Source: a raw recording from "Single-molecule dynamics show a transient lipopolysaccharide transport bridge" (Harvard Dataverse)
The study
The authors label one subunit (LptA, B, C, D or E) of the machine that carries LPS from the inner to the outer membrane of bacteria (inferred to be live Escherichia coli) and follow single molecules by TIRF microscopy, which lights only the cell side next to the coverslip.

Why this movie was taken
It is one of many recordings, made with uninduced controls, of cells carrying an arabinose-inducible LptC-LptA fusion protein; here arabinose was added according to the file name (concentration unknown). Grey: fluorescently labelled LptB, the cytoplasmic ATPase of the inner-membrane complex (tag and dye unknown; subunit inferred from strain numbers). Recordings at this slow frame rate serve for spot lifetimes. No stimulus during the movie. 150 frames, 0.50 s apart (0 to 74.8 s), the start of a 200 s recording; spot-rich 30.7 µm crop, 0.080 µm per pixel, smoothed, static background subtracted, fixed contrast, no bleach or drift correction. Cell outlines are not shown. Spots can also vanish by bleaching, blinking or leaving the lit zone; some may be dye stuck to the glass. Brightness and spot counts are not comparable between movies.

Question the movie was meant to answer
How do single LptB spots behave over time, and how long do they last, when the LptC-LptA fusion is induced?

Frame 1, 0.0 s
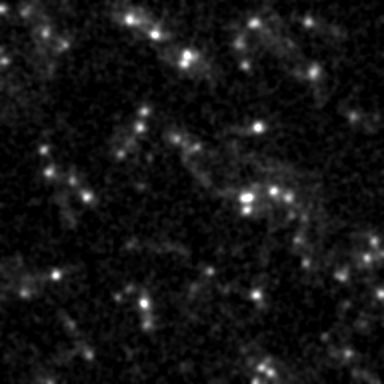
LptB is the ATPase that powers lipopolysaccharide export in these presumed E. coli cells. From other work, two LptB subunits sit on the cytoplasmic face of LptF and LptG, and their ATP cycle lifts LPS out of the inner membrane. LptC passes it to a periplasmic bridge of LptA, which leads to LptD and LptE in the outer membrane. An LptB complex joined to a complete bridge should be tethered to the outer membrane and almost immobile, whereas an unbridged one should diffuse in the inner membrane. Arabinose-induced LptC-LptA fusion covalently links the two periplasmic parts, so it could change how often, or how long, LptB is held in place; spot lifetimes probe this.

At the start, LptB already appears as several dozen compact spots, sharp enough to suggest molecules that barely moved during the exposure. Many lie in short rows or pairs along faint elongated haze that probably marks rod-shaped cells. That haze may be fast-diffusing LptB blurred together, or out-of-focus signal and autofluorescence. The brightest, elongated spots in the central group probably contain more than one labelled LptB, either as neighbouring complexes or two copies in one. Isolated spots could be dye on glass. One frame cannot show persistence, or whether a held LptB is bridged.

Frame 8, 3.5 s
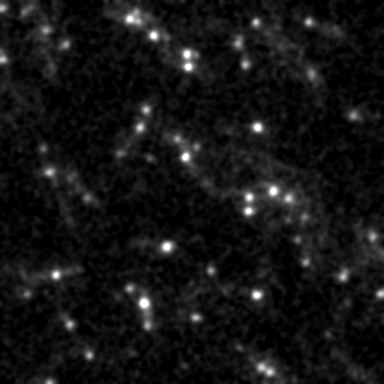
LptB is switching between mobile and held states in some cells while most held molecules stay put. The clearest capture is left of the lower centre: LptB there is a faint elongated streak for the first 2 s, draws into an irregular patch at 2.5 s, and is a compact, bright spot from 3.0 s. This favours the haze containing diffusing LptB, at least here, rather than only autofluorescence. A complex that stops probably did so by joining a periplasmic bridge, which the LptC-LptA fusion might promote, but the movie does not show LptA. Another LptB spot strengthens within the hazy strip above the central group from about 1 s.

Losses occur too. The elongated central spot becomes round by 1.0 s, consistent with one of two labelled LptB leaving or bleaching. An upper-right spot fades into a diffuse streak, as release would look, whereas the left-hand spot that dims at 3.5 s could simply have bleached. Many others persist within a fraction of a micrometre, so their lifetimes exceed 3.5 s.

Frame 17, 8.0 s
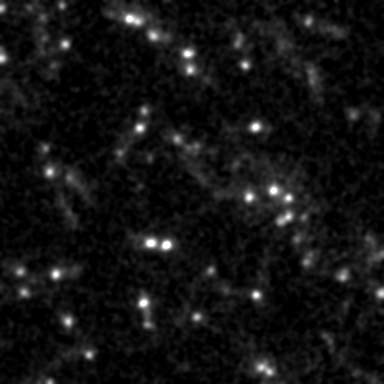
LptB keeps exchanging between mobile and held states, with captures and losses side by side. In the cell left of the lower centre, a second bright LptB gathers from 7.5 s and is held by 8.0 s, about 1.3 µm from the one caught at 3.0 s. They are too far apart to be the two copies in one complex, so these are probably separate complexes held in the same cell. The newcomer stops where faint haze lay, as expected if a diffusing LptB was caught, perhaps by an LptA bridge. At lower left, LptB likewise settles by 6.5 s along a hazy strip that already holds one.

Losses differ in what they leave behind. The spot above the central group weakens and is gone by 6.0 s while a streak persists, which fits release but not uniquely, since haze was already there. The lower-left member of the central group dims at 6.0 s, recovers, then vanishes by 8.0 s; bleaching or unbinding could end it. That dip warns against calling one dim frame a release. Many others have now lasted 8 s.

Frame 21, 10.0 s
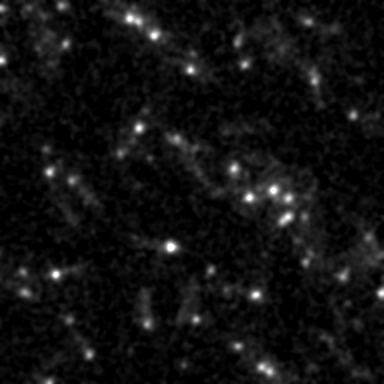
LptB can be held only briefly, as the cell with the bright pair now shows. A third LptB settles beside the pair at 8.5 s and is held through 9.0 s, then it and its neighbour smear together at 9.5 s. By 10.0 s only faint haze marks their sites, which fits release into the inner membrane better than bleaching alone. The remaining LptB sits about 0.35 µm from where it was at 8.0 s after a dimmer, elongated frame. It may have let go and been recaptured, or another molecule may have replaced it, so an apparently long hold could join two shorter ones.

Capture is also clear just above the central group, where faint LptB sharpens from 8.5 s and stays. Elsewhere, an upper LptB vanishes within one frame, as bleaching would do, while one at lower left leaves a streak along its cell, suggesting release. Most of the central group remains held.

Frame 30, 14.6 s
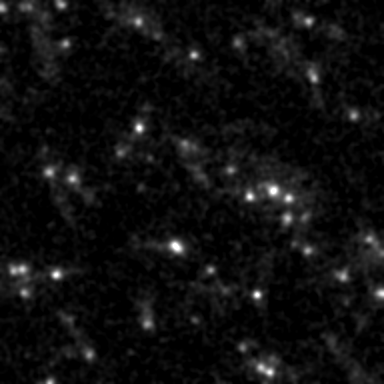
LptB keeps being held again near the same places, best seen in the cell left of the lower centre. By 10.5 s one is compact again about 3 µm from the bright one, where the briefly held third LptB sat at 8.5 to 9.0 s. The bright signal broadens at 11.0 s and has weakened and split in two by 11.5 s. Both sites dim by 12.0 s, then the bright one recovers by 14.6 s, about 0.4 µm from its 10.0 s position. Bleached dye cannot recover, so recapture, a new arrival or blinking must contribute. A nearby cluster of bridges could favour rebinding, but this is a guess.

Holding elsewhere is uneven. Three LptB in the central group stay put throughout, while their upper-left neighbour drops out between 12.0 and 13.1 s; only weak signal returns there. The uppermost row loses three held LptB, leaving one within haze at its upper end, which fits partial release; at its lower end a weak LptB sharpens from 13.1 s and is held at 14.6 s. At far lower left, a close pair forms by 14.1 s. The lower-centre streak comes and goes, strong at 10.0 s, near background at 12.0 s, back at 13.6 s and faint at 14.6 s, as expected of a few mobile LptB entering and leaving the lit zone rather than steady autofluorescence.

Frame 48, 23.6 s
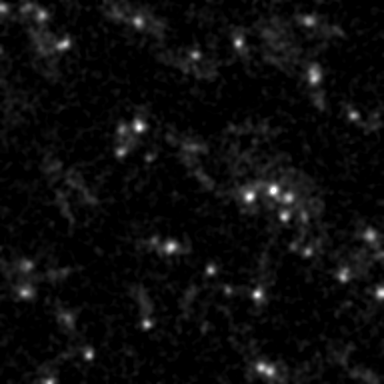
LptB releases without disappearing, most clearly in the cell left of the lower centre. Its bright LptB is held through 19.1 s, weakens by 20.6 s, is only a streak along the cell at 22.1 s, and is compact again at 23.6 s, about 0.4 µm from its 14.6 s site. A visible mobile phase between two holds favours unbinding and recapture over blinking, though a second LptB could be the one caught.

The two LptB at far left both vanish by 16.1 s, yet two haze strips outlast them to 23.6 s. Mobile LptB probably remains there, but bleaching of the held pair is not excluded. Their lower neighbour becomes a short streak by 16.1 s, as release should look.

Holding times clearly differ. A lower-central LptB appears by 17.6 s and is gone by 22.1 s, whereas three in the central group have stayed for the whole 23.6 s, as expected of stably bridged complexes, although immobility alone cannot show a bridge.

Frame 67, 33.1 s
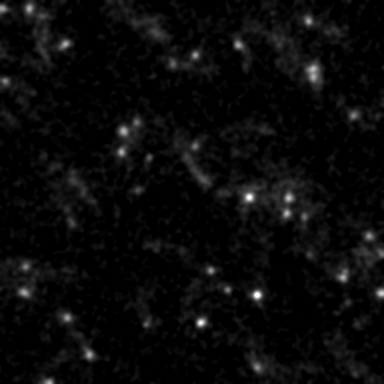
LptB in the cell left of the lower centre repeats its release and recapture, then ends the interval mobile. Its bright signal weakens and splits at 25.1 s, is compact at 26.6 and 28.1 s, spreads by 30.1 s, and forms a streak about 3 µm long at 31.6 s. The surviving streak shows that LptB remained in the membrane, so bleaching alone cannot explain the lost spot; only faint haze persists at 33.1 s.

Capture also continues: near the lower centre, LptB is faint at 26.6 s, bright by 28.1 s and still held at 33.1 s, consistent with joining a bridge. Another, in the upper middle, is bright at 25.1 s, weaker at 26.6 s and gone by 28.1 s, too brief for a lasting attachment.

Long-held LptB disappears too. The upper bright member of the central group and one of the bottom pair vanish between 28.1 and 30.1 s; bleaching or unbinding fits either. Their remaining neighbours are still held, so holding times stay widely mixed.

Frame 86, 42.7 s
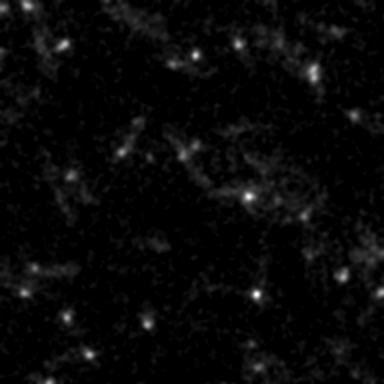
LptB is lost from long-held sites while new captures continue where mobile molecules lie. In the central group, one LptB is gone by 40.2 s, and the one below it fades out by 42.7 s. Near the lower centre, another bright LptB also disappears between 42.2 and 42.7 s. Holds of many seconds therefore still end, by unbinding or bleaching, so even stable-looking attachments need not be permanent.

The longest new hold is in the hazy cell at mid-left, where LptB becomes compact by 36.1 s and is still there, weaker, at 42.7 s. It starts within about 0.1 µm of the place where one of the far-left pair was held until 15.6 s, so this site has been used twice. In the streak just above the central group, LptB is held for only about 1 s, from 40.7 to 41.7 s, within about 0.3 µm of where one stopped between 1 and 6 s. Its spot has almost gone at 42.2 s and returns weakly at 42.7 s while the streak remains, which fits release better than bleaching of all the LptB there.

In the trio left of centre, the upper-left LptB is absent by 34.6 s, reappears at nearly the same site at 39.7 s and is gone by 40.7 s. Rebinding at a local bridge could do this, but so could dye blinking.

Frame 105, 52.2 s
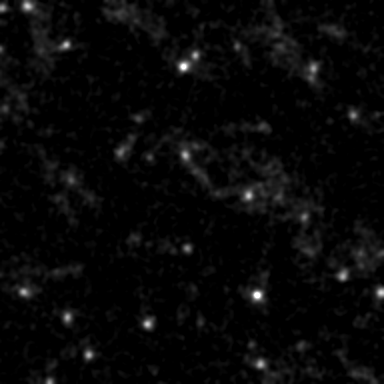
LptB can move while staying compact, so a sharp spot is not always an anchored complex. In the upper-middle pair, the left LptB is compact by 43.2 s, bright at 44.7 s, weak at 46.2 s and bright again by 47.2 s, and it creeps about 1.1 µm toward its neighbour by 49.2 s, mostly by 0.3 µm or less per frame. The neighbour stays within about 0.1 µm, so drift cannot explain the movement. Slow diffusion fits better than a single release and recapture, though the weak frame leaves room for a second LptB to have replaced the first.

The cell just above the central group shows the fast mobile phase. Its LptB loses its compact spot by 43.7 s, leaving a streak through 51.7 s, then one is held again at 52.2 s within about 0.2 µm of the old site. That supports return to a local bridge, although the same molecule need not have come back. Mid-left LptB likewise spreads into haze by 43.2 s and is compact again at 47.2 s, so its earlier hold did end.

At far lower left, LptB held through 45.7 s is only a streak by 47.2 s, as release would look. Several lower LptB remain held. One of them, at lower left, brightens by nearly half between about 43 and 48 s without moving; a second labelled LptB may have joined it, but the gradual rise could also be membrane settling closer to the glass.

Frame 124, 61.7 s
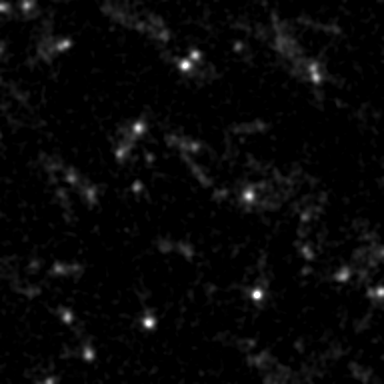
LptB is being released at several sites while mobile molecules are caught at others. Near the field centre, LptB is still held at 53.7 s, but by 55.2 s only a streak along the cell remains, so the recapture seen at 52.2 s was short. In the cell left of the lower centre, the LptB compact at 53.7 s likewise becomes a streak by 55.2 s, and the bottom one spreads into haze by 57.2 s. These remnants favour unbinding, whereas the lone LptB at far right fades out by 60.2 s, which bleaching could equally explain.

The clearest capture is just up and left of centre: LptB lies along a streak until about 55.7 s, is weak but compact by 56.7 s and bright from 57.7 s, near one end of the streak. It then shifts about 0.4 µm before 61.7 s, so it slows sharply rather than stopping dead, as a complex might before or without full anchoring.

In the upper-middle pair, the left LptB dims at 57.2 and 60.2 s and recovers each time while its neighbour stays visible. Each dip comes as it shifts by about 0.2 to 0.3 µm, so movement during the exposure explains the dimming better than bleaching or blinking.

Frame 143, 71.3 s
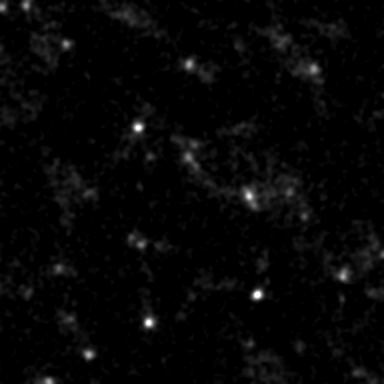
LptB lets go and is caught again within the small area where it was held, most clearly in the upper-middle pair. One member is gone by 63.3 s and the bright one fades to a diffuse patch at 64.8 s, leaving only faint haze through 68.8 s. A compact LptB is back from 69.3 s. It lies about 0.4 µm from the last held position at 69.8 s, shifts to within about 0.1 µm of it by 70.3 s, then weakens beside a hazy patch by 71.3 s. The roughly 4 s diffuse phase favours release and rebinding over pure blinking. Because the spot wanders while compact, the return points to a favoured area rather than one exact anchoring point, and a different LptB could have arrived.

Near the field centre, a second LptB settles by 66.3 s about 0.9 µm from a held one and remains beside it, probably a separate complex. Another is caught on the neighbouring streak at 67.8 s and stays, weaker, to 71.3 s.

At lower left, a held LptB spreads into haze by 71.3 s, as release would look. The bright one at the right edge is lost by 69.8 s, where bleaching fits too. Two bright lower LptB stay fixed throughout, so long and short holds still coexist.

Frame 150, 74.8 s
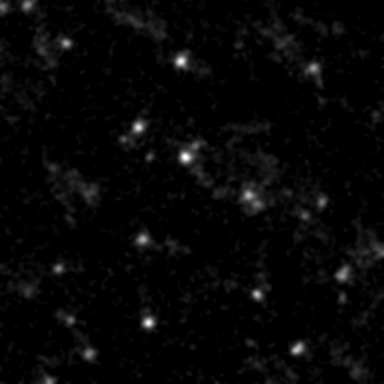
LptB is still being caught and lost as this excerpt ends, with about as many held at 74.8 s as at 71.3 s. On the hazy streak just up and left of centre, LptB is weak and spread out at 71.8 s, gathers by 72.3 s, and is bright and held from 73.3 to 74.8 s. Another stops at lower right between 73.3 and 73.8 s and stays, so capture can finish within about half a second. In the cell left of the lower centre, two LptB are compact by 71.8 s, both nearly gone at 72.8 s, and one is bright again from 73.3 s; such quick loss and return fits rebinding or blinking.

In the upper-middle pair, LptB is diffuse through 72.3 s and compact at 73.3 s, then shifts about 0.5 µm by 74.8 s while remaining sharp. Compact therefore does not always mean anchored: this LptB is probably diffusing slowly, or rebinding between close sites.

Of the two fixed lower LptB, the right one loses roughly a third of its signal between 71.3 and 73.3 s without moving, while the left one does not. One dye bleaching would drop within a frame or two, so the gradual fall also allows the complex to have moved deeper from the glass. Holds thus range from under a second to tens of seconds; without a control or visible LptA, the fusion's effect cannot be judged here.

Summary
LptB, the ATPase driving LPS export, switched between mobile and held states throughout the 74.8 s. An LptB complex joined to a complete LptA bridge should be tethered to the outer membrane, where proteins such as BtuB and FepA are confined to regions of about 0.5 µm or less (PMC5147803); an unbridged one should diffuse. At 0 s dozens of LptB were held as compact spots, many along haze that probably marks cells. Captures showed by 3.0 s, when a streak became a spot, and again at 57.7 and 73.3 s. Releases left streaks along the cell, as at 22.1, 31.6 and 55.2 s. In the cell left of the lower centre, LptB was caught at sites up to about 3.6 µm apart (10.0, 52.2 and 74.8 s). Several lower sites stayed occupied throughout. The upper part of the uppermost row kept only haze by 33.1 s, consistent with release plus bleaching. Held LptB fell from about 51 to 22, which uncorrected bleaching could explain.

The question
Partly answered. Single LptB spots appear, persist, spread into streaks and return, with visible holds ranging from about a second or less (8.5 to 9.0 s) through several seconds (17.6 s until loss by 22.1 s) to more than 74.8 s at sites occupied from first frame to last. Sequences at 19.1 to 23.6 s and 61.7 to 69.8 s show holds ending without complete loss of signal, so bleaching is not the only cause. Two uninduced recordings show a similar mix of short and long holds. At equal detection settings, new holds of at least 1 s have a median of 2.5 to 4.0 s in three induced recordings, including this one, and 2.0 to 2.5 s in the two uninduced ones. That hints at longer holding with the fusion, but the difference disappears for one induced recording when detection is scaled to its noise, and bleaching and brightness are uncorrected. True lifetimes therefore remain unmeasured, long holds are cut off by the movie's end, and some fixed spots may be dye on glass.

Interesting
Compact LptB is of two kinds. Of 59 holds of about 7 s or more, 36 show almost no net movement, while 12 spread steadily at more than 0.003 µm²/s. The upper-middle LptB is the fastest, about 0.01 µm²/s, covering over 1 µm while its neighbour stays fixed. Slow movers could be unbridged, loosely bridged, or bridged to a moving partner. Fairly sure of the movement, not of molecular identity; faster two-colour tracking with LptD would help.

LptB returns to recent sites. Excluding dim spots, after a site had been empty for about 5 s, 10 of 29 new holds began within 0.24 µm of an earlier one, against about 3 expected for random points on the surrounding haze. After 10 s the excess disappears (2 of 21). Quick rebinding or slow blinking fits better than lasting marked sites, although the mid-left site was reused after 20 s. Moderate confidence; the haze is a rough stand-in for cell outlines.

Occupied does not mean one molecule. A fixed lower-left site more than doubled in brightness between about 36 and 48 s, and a fixed lower one dimmed by about a third over 2 s from 71.3 s. Arrival or loss of a labelled copy, or movement nearer to or farther from the glass, could do this. Low confidence; step counting against single-dye standards would test it.

